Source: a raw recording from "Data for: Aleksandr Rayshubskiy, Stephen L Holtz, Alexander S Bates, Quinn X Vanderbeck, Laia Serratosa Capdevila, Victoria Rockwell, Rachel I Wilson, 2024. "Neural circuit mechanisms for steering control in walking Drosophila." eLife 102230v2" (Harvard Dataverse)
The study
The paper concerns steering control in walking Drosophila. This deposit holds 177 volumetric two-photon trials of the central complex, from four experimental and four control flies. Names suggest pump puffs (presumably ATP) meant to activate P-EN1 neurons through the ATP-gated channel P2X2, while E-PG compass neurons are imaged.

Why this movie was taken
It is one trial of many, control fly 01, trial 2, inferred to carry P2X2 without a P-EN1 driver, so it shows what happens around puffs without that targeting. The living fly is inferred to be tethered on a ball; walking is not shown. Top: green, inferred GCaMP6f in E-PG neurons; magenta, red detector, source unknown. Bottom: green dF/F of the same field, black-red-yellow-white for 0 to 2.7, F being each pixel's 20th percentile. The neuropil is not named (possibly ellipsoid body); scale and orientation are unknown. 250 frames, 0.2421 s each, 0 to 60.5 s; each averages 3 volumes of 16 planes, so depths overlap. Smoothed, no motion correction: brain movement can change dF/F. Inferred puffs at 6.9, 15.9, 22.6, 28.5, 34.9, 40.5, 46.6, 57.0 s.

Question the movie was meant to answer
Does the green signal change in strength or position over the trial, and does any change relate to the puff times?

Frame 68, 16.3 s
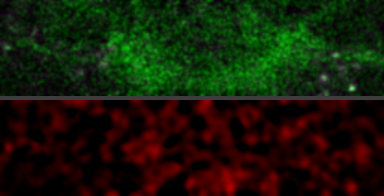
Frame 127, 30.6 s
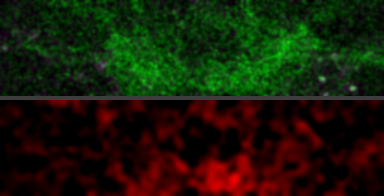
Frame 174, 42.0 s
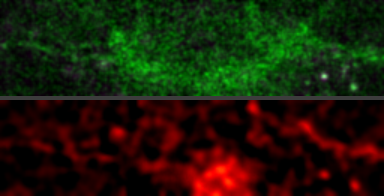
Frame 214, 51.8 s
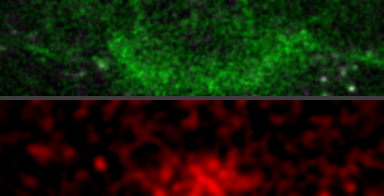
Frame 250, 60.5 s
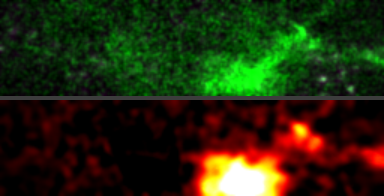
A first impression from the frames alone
One E-PG subset fires repeatedly at the same place, at fairly regular intervals in the later trial. Seen: seven bursts recur at one site, with onsets near 8.7, 20.6, 27.6, 35.0, 42.8, 52.0 and 59.2 s. After the second burst the intervals are only about 7 to 9 s. The inferred puffs are also irregularly spaced, at 5.6 to 10.4 s, yet burst lags after puffs scatter from 0.1 to 5.4 s, so the puffs do not pace the bursts. Known: bump position follows heading. Inference: the fly may be returning to a preferred heading in a slow left-right turning rhythm, or the network may favour one location whatever the heading. Seven events are few for claiming a rhythm.

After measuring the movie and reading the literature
Fly compass signal keeps returning to one spot
In one control fly, activity of the brain's compass cells flared seven times at the same place in a minute, later about every 7 to 9 seconds and with no detectable link to the puffs; the fly may have been turning away from and back to one heading, but its walking is not shown, so the cause is untested.

The test that would settle the cause, aligning the fly's turning to the flares, cannot be run: walking is not shown, and no second trial of this fly was offered.

A fly's compass neurons (E-PG cells) carry one patch of activity, the bump, whose place on a ring stands for heading. In this control movie the signal flared seven times, seven of seven at one place in the lower right of the ring. Onsets were 9.0, 20.6, 27.6, 34.9, 42.6, 51.8 and 59.1 s, with centroids within about 13 pixels and peaks of 0.6 to 2.15 over baseline. The first reader's times and place are correct. Motion, duplicated frames and overall brightness do not explain them.

Where does the activity go between flares? The left arm rose clearly after three of six completed flares, more than random windows give (p = 0.006). It did not rise before flares, and the two arms are uncorrelated outside them. So a bump swinging between two places is only partly seen.

The later intervals are 7.0 to 9.2 s. The autocorrelation peak of 0.53 at 7.5 s exceeds all 2,000 red-noise surrogates and survives equalising flare height (p = 0.009). But the first half alone is not significant (p = 0.09), the all-interval test with a dead time gives p = 0.07, and none of five other movies shows a rhythm after correction. Six intervals in one movie do not make an oscillator.

Puffs do not detectably set the timing (p = 0.35, 0.71), while the same test finds a fall after puffs in experimental fly 23 (p = 0.0003). The paper says puffs were timed by hand to obtain large bump jumps, so puff times may depend on bump position.

The making of the movie could shape the picture. Depth averaging, a clipped lower edge and per-pixel baselines could exaggerate the right site over the left, and hide the bump elsewhere. They would not create repeated flares: the rise is also in the raw green signal. One 60 s excerpt could flatter the rhythm.

The favoured account, inferred at about 55%, is a fly turning away from and back to one heading. The source paper reports spontaneous bump movement, and a 35% return rate after jumps in controls; elsewhere flies return to a previous heading after imposed rotation. Unequal visibility, amplitude changes with turning speed and a network preference remain open. What is left as new is a small description in one trial.

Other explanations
1. Unequal visibility round the ring (labelling, averaging over depth, clipped lower edge, dim upper ring): a bump that wanders is seen mainly in the bright sector. About 20% as the main cause, and a likely contributor to the first explanation. For: left 98th percentile 0.53 versus right 2.02; weak, scattered peak sectors between bursts. Against: does not explain growth at a fixed site or regular timing.
2. Bump amplitude switching up and down with behavioural state at one heading. About 10%. For: between-burst signal is weak and left and right are uncorrelated there; amplitude is known to vary with rotational speed. Against: transfer to the left after 3 of 6.
3. Intrinsic network preference or oscillation independent of heading. About 10%. For: dominant site in each movie. Against: site changes in fly02 trial 14; no rhythm in 5 other movies. Not decidable without ball data.
4. Puff-driven bursts. About 3%. Against: p=0.35, 0.71, R=0.15, while the same test finds a fall after puffs in experimental fly 23 (-0.46, p=0.0003). Caveat: puffs were timed by hand to obtain large bump jumps, so the shift test is not a clean causal test.
5. Motion or focus. About 2%: small shifts, flat background.
Separately, about 30% that the regularity (not the bursts) is chance: one movie chosen from many, six intervals, one significant half.

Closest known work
Nearest: PMC12279373 (opened in passages): same deposit and signal, spontaneous bump movement and returns in controls. Left as new: only the description of seven same-site visits with near-regular later timing and rising amplitude in one trial. PMC10881393 (opened in passages): flies return to their previous heading after imposed virtual rotations, E-PG phase following; here nothing was imposed on heading. PMC9729112 (opened in passages): bump amplitude is higher at higher rotational speed; no locomotion here. PMC12321575 (opened in passages): bump amplitude and heading consistency rise with cue intensity; cue unknown here. PMC5440168 (opened in passages): E-PG bump follows turns in darkness; no rhythm noted in the passages read. PMC12714015 (abstract opening only, not opened): consistent goal angle over days to weeks.

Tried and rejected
My own earlier wording, that the bump moved to the left arm after each completed strong burst: narrowed to 3 of 6 clear cases after a window test; a left-right seesaw between bursts was not found (r=0.00). Puff pacing: not detected. Motion, repeated frames, global brightness: rejected. A red-channel event: r=0.80 with green fits about 4% bleed-through. A shared 7-9 s rhythm: 0 of 5 other movies. A 0.3 threshold adds a brief crossing at 41.9 s, so 0.5 was used. In fly02 trial 8 the first 30 frames were dropped from the rhythm test because brightness steps near 6 s.

